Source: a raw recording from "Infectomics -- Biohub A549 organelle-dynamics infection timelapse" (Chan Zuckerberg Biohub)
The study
Live human A549 lung adenocarcinoma cells carrying a fluorescent organelle reporter and a viral-infection sensor are filmed on Mantis, a correlative label-free and light-sheet microscope. The archive was made to follow organelles over time with and without Zika or dengue virus; with this marker it holds uninfected and dengue (MOI 5) fields.

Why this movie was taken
It is one uninfected control field (well B3, no virus or vehicle added) of eight in wells B1 and B3, not chosen for what it shows. Top: fluorescence, green = SEC61B (endoplasmic reticulum), magenta = mCherry sensor. From general knowledge, not the record, such sensors are anchored in the ER and move to the nucleus when cut by the viral protease. Bottom: label-free phase, same field, one plane. 0.189 µm per pixel; 125 frames, 10 min apart, from 4 h to 24.67 h after the plate's other wells were infected. Fluorescence is a projection that may not span the cells' depth, shown with gamma 0.7; the brightest parts can saturate. Bleaching, drift and focus are uncorrected. Fields of one well may overlap.

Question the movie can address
Without virus, what do the ER marker, the sensor and the cells' shape, position and number do over about 21 h, if anything changes?

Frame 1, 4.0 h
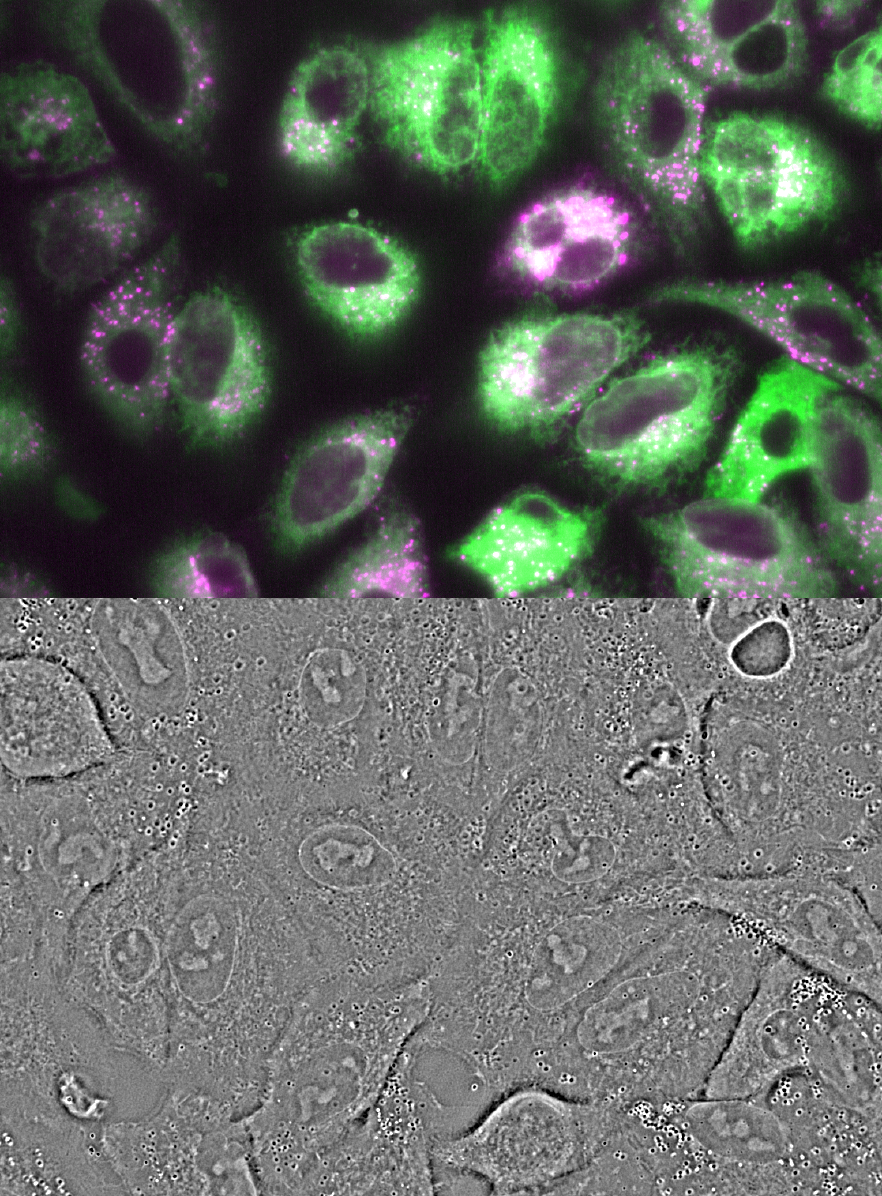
These A549 cells, an epithelial line from lung adenocarcinoma, form a nearly continuous sheet, and most are in interphase: phase shows smooth nuclear outlines enclosing large, irregular nucleoli. SEC61B belongs to the translocon, through which new secretory and membrane proteins enter the ER, so it traces that membrane from the nuclear envelope through dense perinuclear ER to fine peripheral tubules, clearest in the two neighbouring central cells. Its level differs greatly between cells, probably reflecting unequal reporter expression more than unequal amounts of ER.

Dengue remodels ER membranes to replicate, and its protease should release the ER-anchored sensor into nuclei. This uninfected field asks how much ER, sensor and cell behaviour change without virus.

At the start, no nucleus stands out as sensor-filled. The faint nuclear haze could be uncleaved sensor above or below the nucleus, or a little leakage. Many cells carry cytoplasmic sensor puncta, probably lysosomes, since mCherry resists acid and degradation. One cell with two nuclear profiles holds far more sensor, in large peripheral clumps, suggesting overexpression or aggregation. Another, near the upper edge, has a large ER-free compartment beside its nucleus, probably a vacuole. The control population is therefore varied from the outset, so unusual sensor patterns alone cannot indicate infection.

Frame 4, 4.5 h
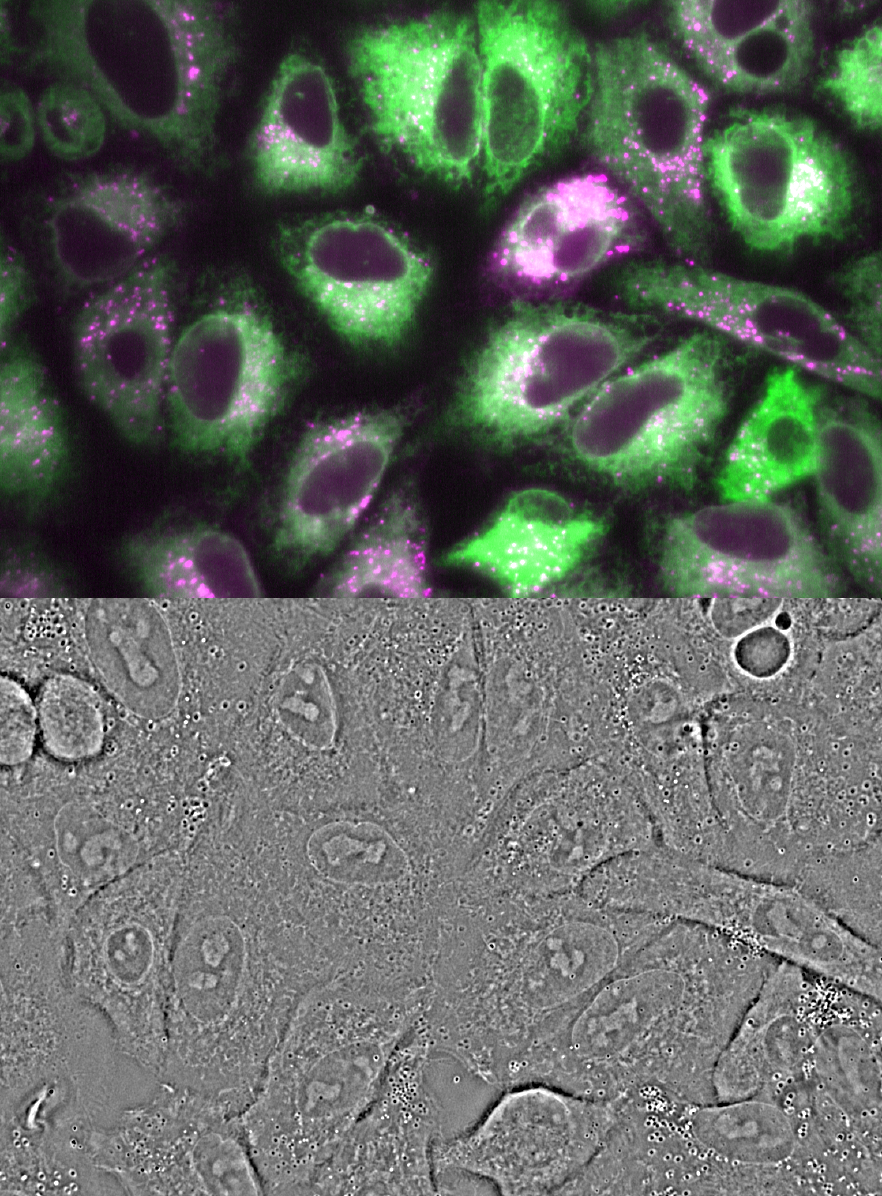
The cell at the left edge completes division within half an hour, showing that this uninfected population is proliferating. Already thick and lacking a clear nuclear outline at 4.0 h, it pulls into a sphere by 4.2 h, elongates and pinches at its middle by 4.3 h, and appears as two rounded, closely apposed daughters by 4.5 h. Anaphase and furrowing therefore probably fall within about 20 min. SEC61B marks both daughters, so each inherits ER; in other cells, mitotic ER is largely excluded from the spindle and then rewraps the chromatin as the nuclear envelope reforms. Sensor signal inside these small round cells cannot be called nuclear, because cytoplasm overlaps the chromosomes.

Elsewhere, the elongated cell on the right broadens its tapered end into a blunt front reaching further between its neighbours, consistent with migration. Several nuclei look darker and lose their overlying ER pattern, probably because the sampled depth shifted. No interphase nucleus gains sensor, consistent with no protease activity.

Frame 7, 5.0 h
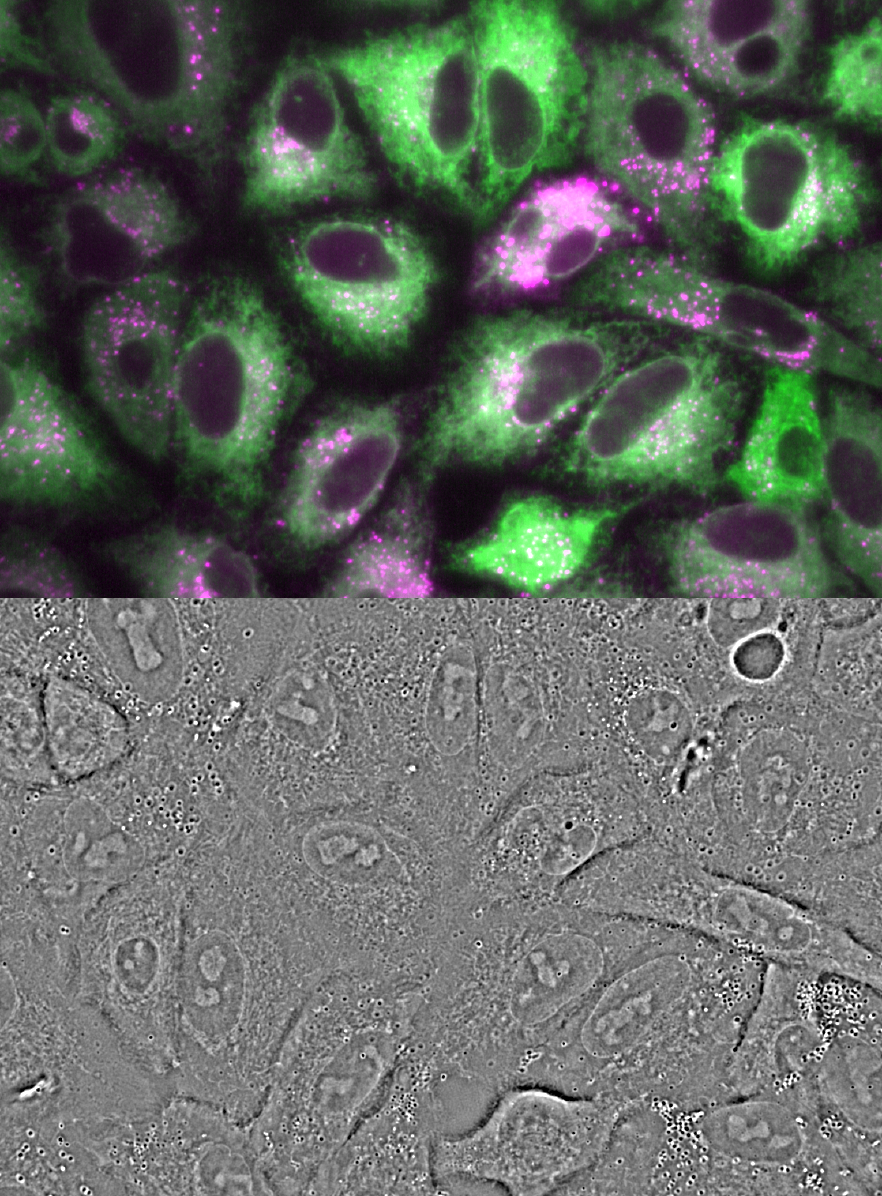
The two newborn daughters at the left edge are leaving mitosis and respreading: within half an hour their rounded outlines flatten into angular shapes pressed along a straight shared border. Loss of mitotic cortical tension and renewed adhesion probably drive this. In the daughter lying fully in view, a dark nucleus is now distinct within SEC61B-labelled ER, and sensor signal gathers into a compact cluster beside it. That cluster probably reflects lysosome-like puncta drawn toward the centrosome as interphase microtubule transport resumes. With the nucleus resolved, the signal can be placed outside it, easing the earlier ambiguity.

The elongated cell keeps advancing: its nucleus moves about 7 µm and its blunt front roughly 4–6 µm, with sensor puncta between them, supporting the migration reading. Another cell at the left edge moves further into the field, bringing its nucleus into view.

In the very bright SEC61B cell near the lower edge, ER now obscures the nucleus and the phase outline is harder to follow; early rounding or a depth shift could explain this. Interphase nuclei still show no sensor accumulation.

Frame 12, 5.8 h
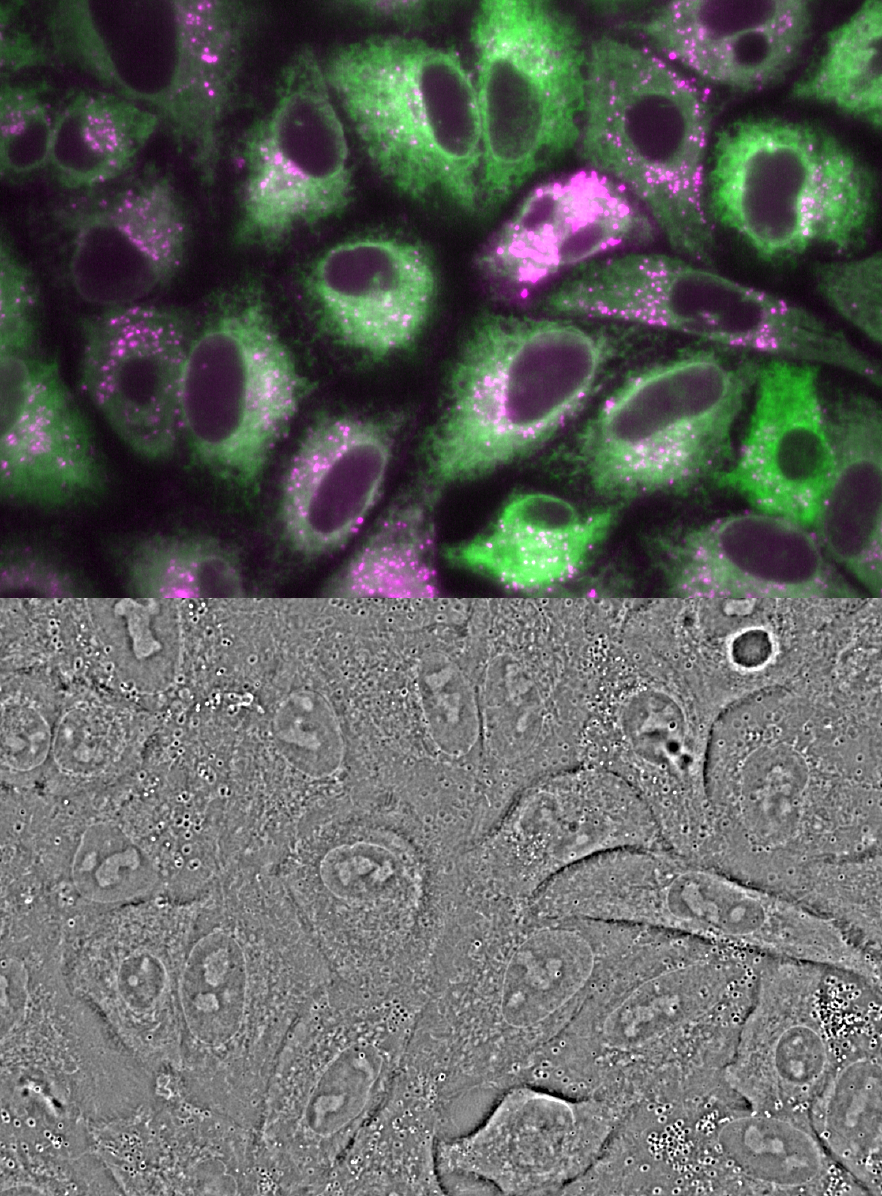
The two daughters at the left edge are now re-establishing interphase. Over 50 min they spread further, the fully visible one widening from roughly 14 to 20 µm, and smooth nuclear outlines with nucleoli become distinct. This fits nuclear regrowth by import, with ribosome production resuming. Sensor puncta beside the nucleus loosen from a tight knot into a broader cluster, probably as the cytoplasm flattens and vesicles disperse along microtubules.

The very bright SEC61B cell near the lower edge was not rounding for mitosis: from about 5.5 h an ER-rimmed nucleus emerges while the cell keeps its tapered shape. Its nucleus had probably been hidden by overlying ER, then uncovered by nuclear repositioning or a shift in sampled depth.

The elongated cell keeps migrating. Its nucleus advances about 10 µm and its front about 5 µm, moving along the border of the sensor-rich cell. The vacuole near the upper edge, about 10 µm across at the start, shrinks from about 8.5 to 7 µm, perhaps losing fluid. Sensor remains excluded from interphase nuclei despite this remodelling.

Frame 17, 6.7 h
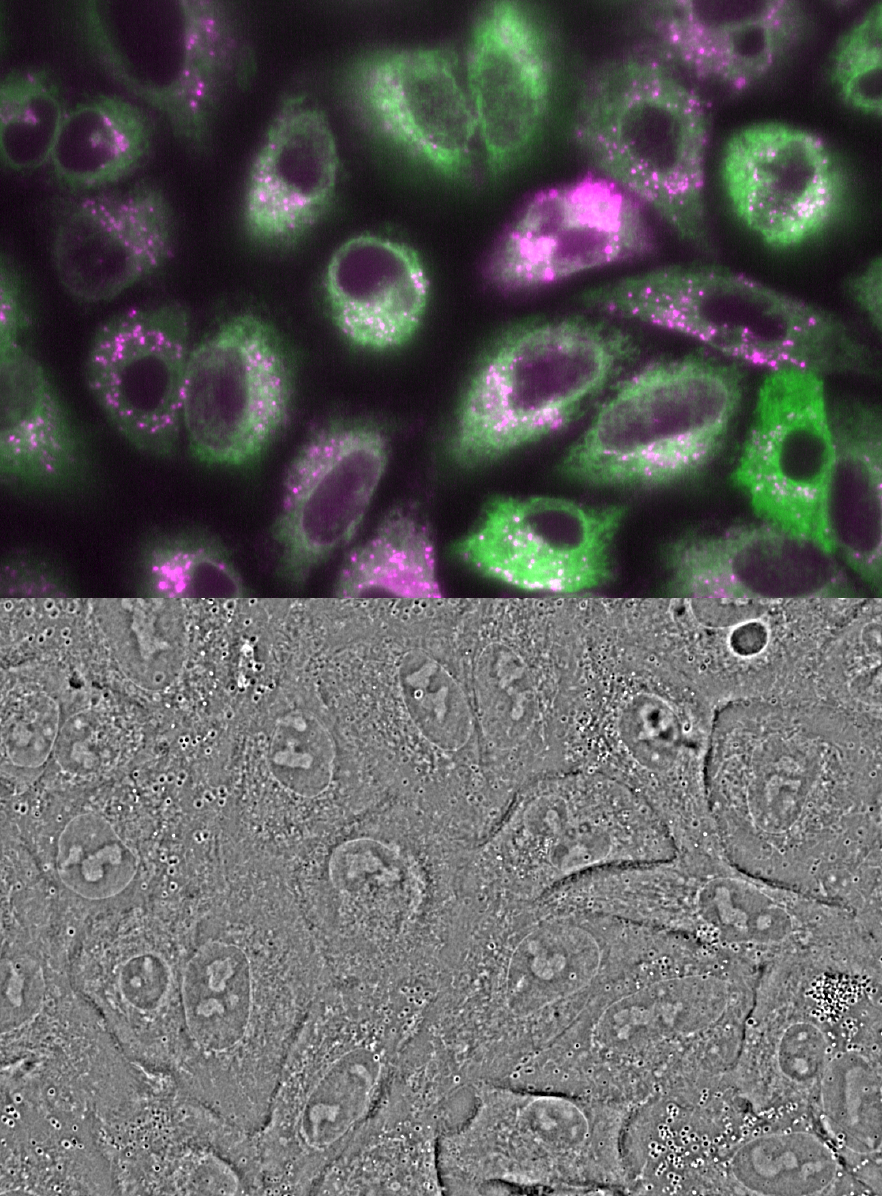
The crowded sheet is redistributing its contacts, and the elongated cell appears to reverse. Its nucleus holds until about 6.2 h, then moves about 4–5 µm away from the sensor-rich cell, and the end that had been advancing narrows. The sensor-rich cell extends its edge into this space, while the large cell at the upper right pushes a broad margin toward the elongated cell. Contact inhibition or crowding could redirect it, but one reversal cannot separate these from wandering.

The very bright SEC61B cell near the lower edge flattens from a tapered to a broader shape, and phase now resolves its nucleus and nucleoli, consistent with renewed adhesion. The vacuole keeps shrinking slowly.

In many cells, peripheral ER tubules fade and ER pattern overlies nuclei by 6.7 h, while phase shows those cells still spread. A shift in sampled depth explains this better than collective ER retraction. The daughters' sensor puncta look compact again, weakening my earlier dispersal reading. Interphase nuclei still gain no clear sensor.

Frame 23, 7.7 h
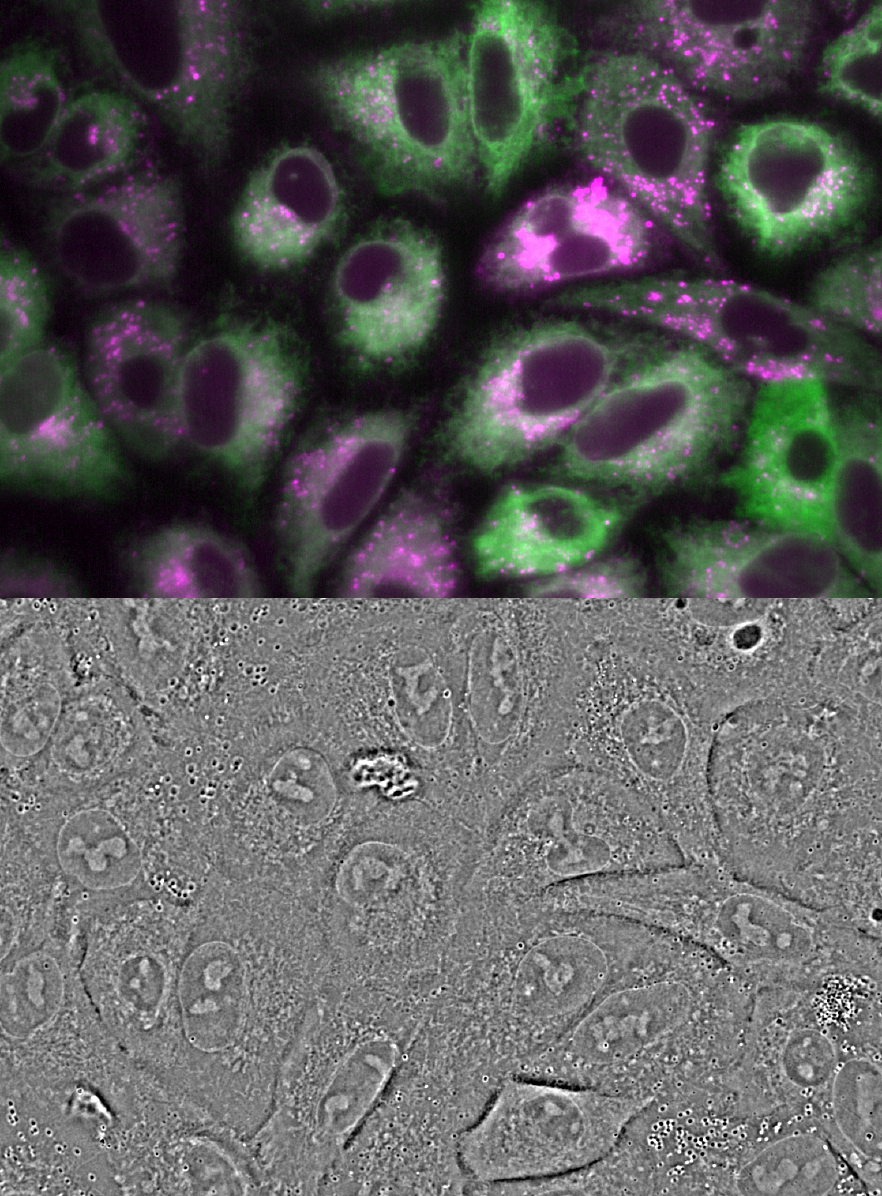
The sheet is still rearranging through local traction and retraction. The very bright SEC61B cell near the lower edge pulls in its lower and lateral margins: its ER narrows by about 4 µm, its phase border sharpens, and ER again overlies the nucleus. It is probably thickening, so the flattening in my last note was transient. A sensor-bearing neighbour appears along the withdrawn side. The elongated cell's nucleus moves about 4–5 µm further from the sensor-rich cell while its narrow tip stays put, suggesting that an adhesion holds the trailing end. The two central neighbours' nuclei draw about 7 µm closer and their peripheral ER now meets.

Many nuclei darken again and fine ER tubules return; this reversibility supports a depth shift over ER loss. The vacuole shrinks to about three-quarters of its earlier diameter, extending the slow decline. A SEC61B-bright patch near the upper pair tracks a drifting refractile fragment, so it is not ER outgrowth. Sensor stays mainly cytoplasmic; the daughter's puncta now overlap its nucleus, probably from above.

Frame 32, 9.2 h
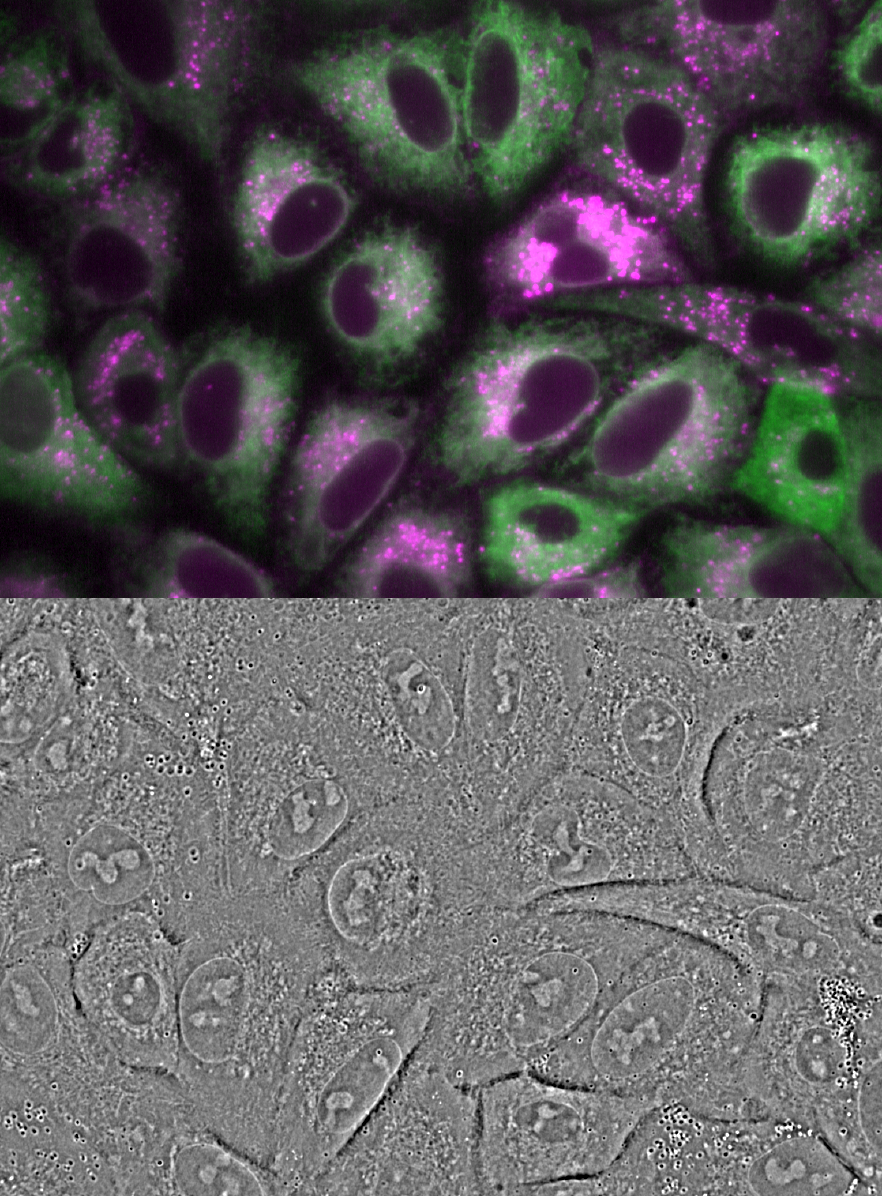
The nuclei and organelles are repositioning within cells that otherwise keep their neighbours. In the compact cell left of the upper pair, the nucleus shifts about 5 µm and tilts while the sensor puncta pass from below it to its upper-left side. This reorganisation develops over more than an hour, so it probably reflects cytoskeletal forces turning the nucleus–centrosome axis rather than sensor redistribution.

The very bright SEC61B cell near the lower edge relaxes: its nucleus clears by 8.0 h and its ER then spreads, so its contraction was reversible. The right cell of the upper pair also broadens while its SEC61B dims, consistent with flattening. The elongated cell's nucleus retreats about 5 µm more while its thin tip stays put, supporting the idea of a persistent adhesion.

The vacuole keeps shrinking rather than vanishing: it is about 3.5 µm across at 8.0 h and under 3 µm by 8.8 h, still a dark, ER-poor profile beside the nucleus at 9.2 h. Smaller low-index bodies appear next to it from about 8.2 h, perhaps separate vacuoles or pieces shed from it. Even with these rearrangements, interphase nuclei gain no clear sensor.

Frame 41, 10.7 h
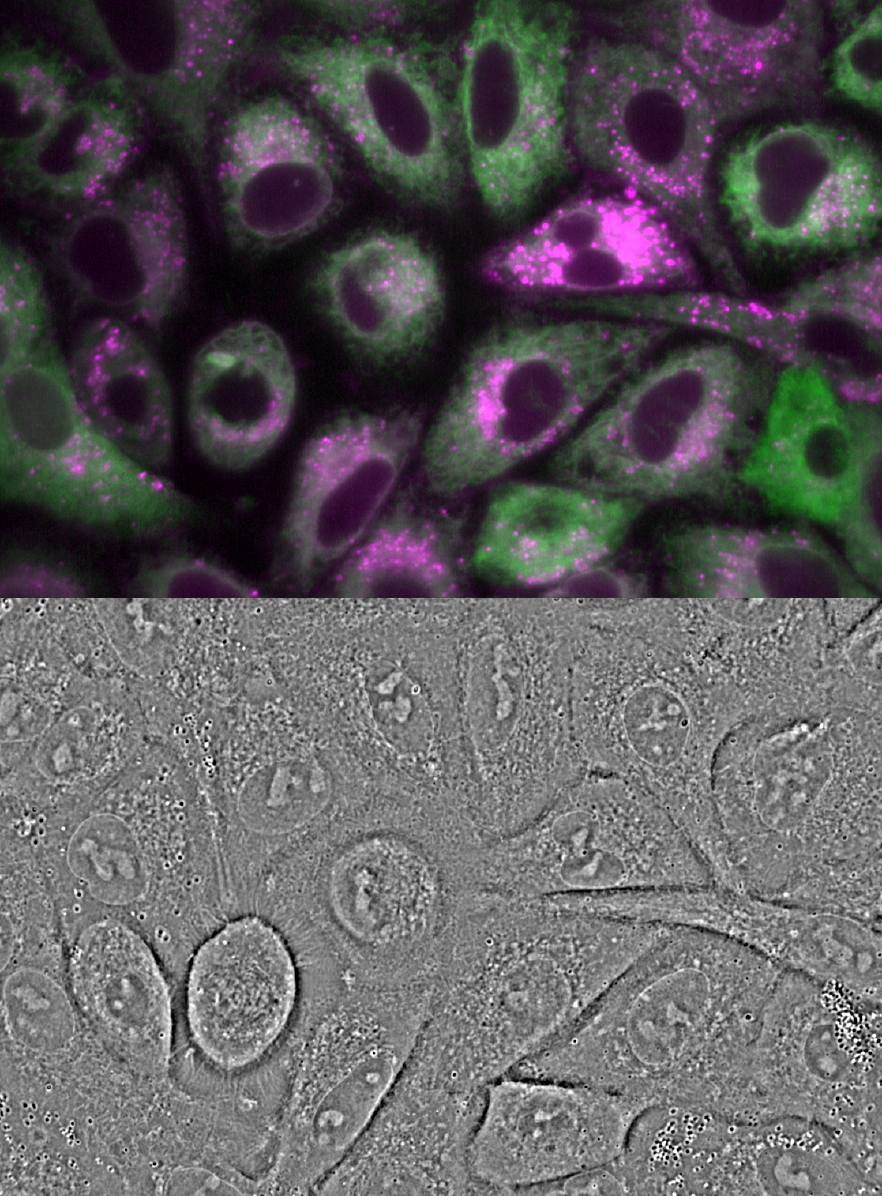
The oval cell toward the left, beside the small sensor-bearing cell, enters mitosis. Its nucleus is still smoothly outlined in SEC61B at 10.2 h. By 10.3 h that outline becomes irregular and the nucleoli are gone before the cell has rounded; at 10.5 h it pulls in on fine retraction fibres, and by 10.7 h it is a refractile oval. SEC61B-labelled ER now surrounds a dark central zone, consistent with chromosomes and spindle excluding membrane. No plate is resolved, so this could be late prometaphase or metaphase. A SEC61B-bright patch toward one pole may be stacked ER.

The sensor haze in this nucleus drops by more than half between 10.2 and 10.3 h, while haze in neighbouring nuclei does not. Overlying cytoplasm should not fade like this, so some haze was probably a soluble nuclear pool, released at envelope breakdown. This favours slight virus-independent leakage over my out-of-plane explanation.

The upper pair and the two central neighbours draw apart along their borders, and the very bright lower cell's nucleus is obscured again. The elongated cell's nucleus retreats about 10 µm further, while interphase nuclei gain no sensor.

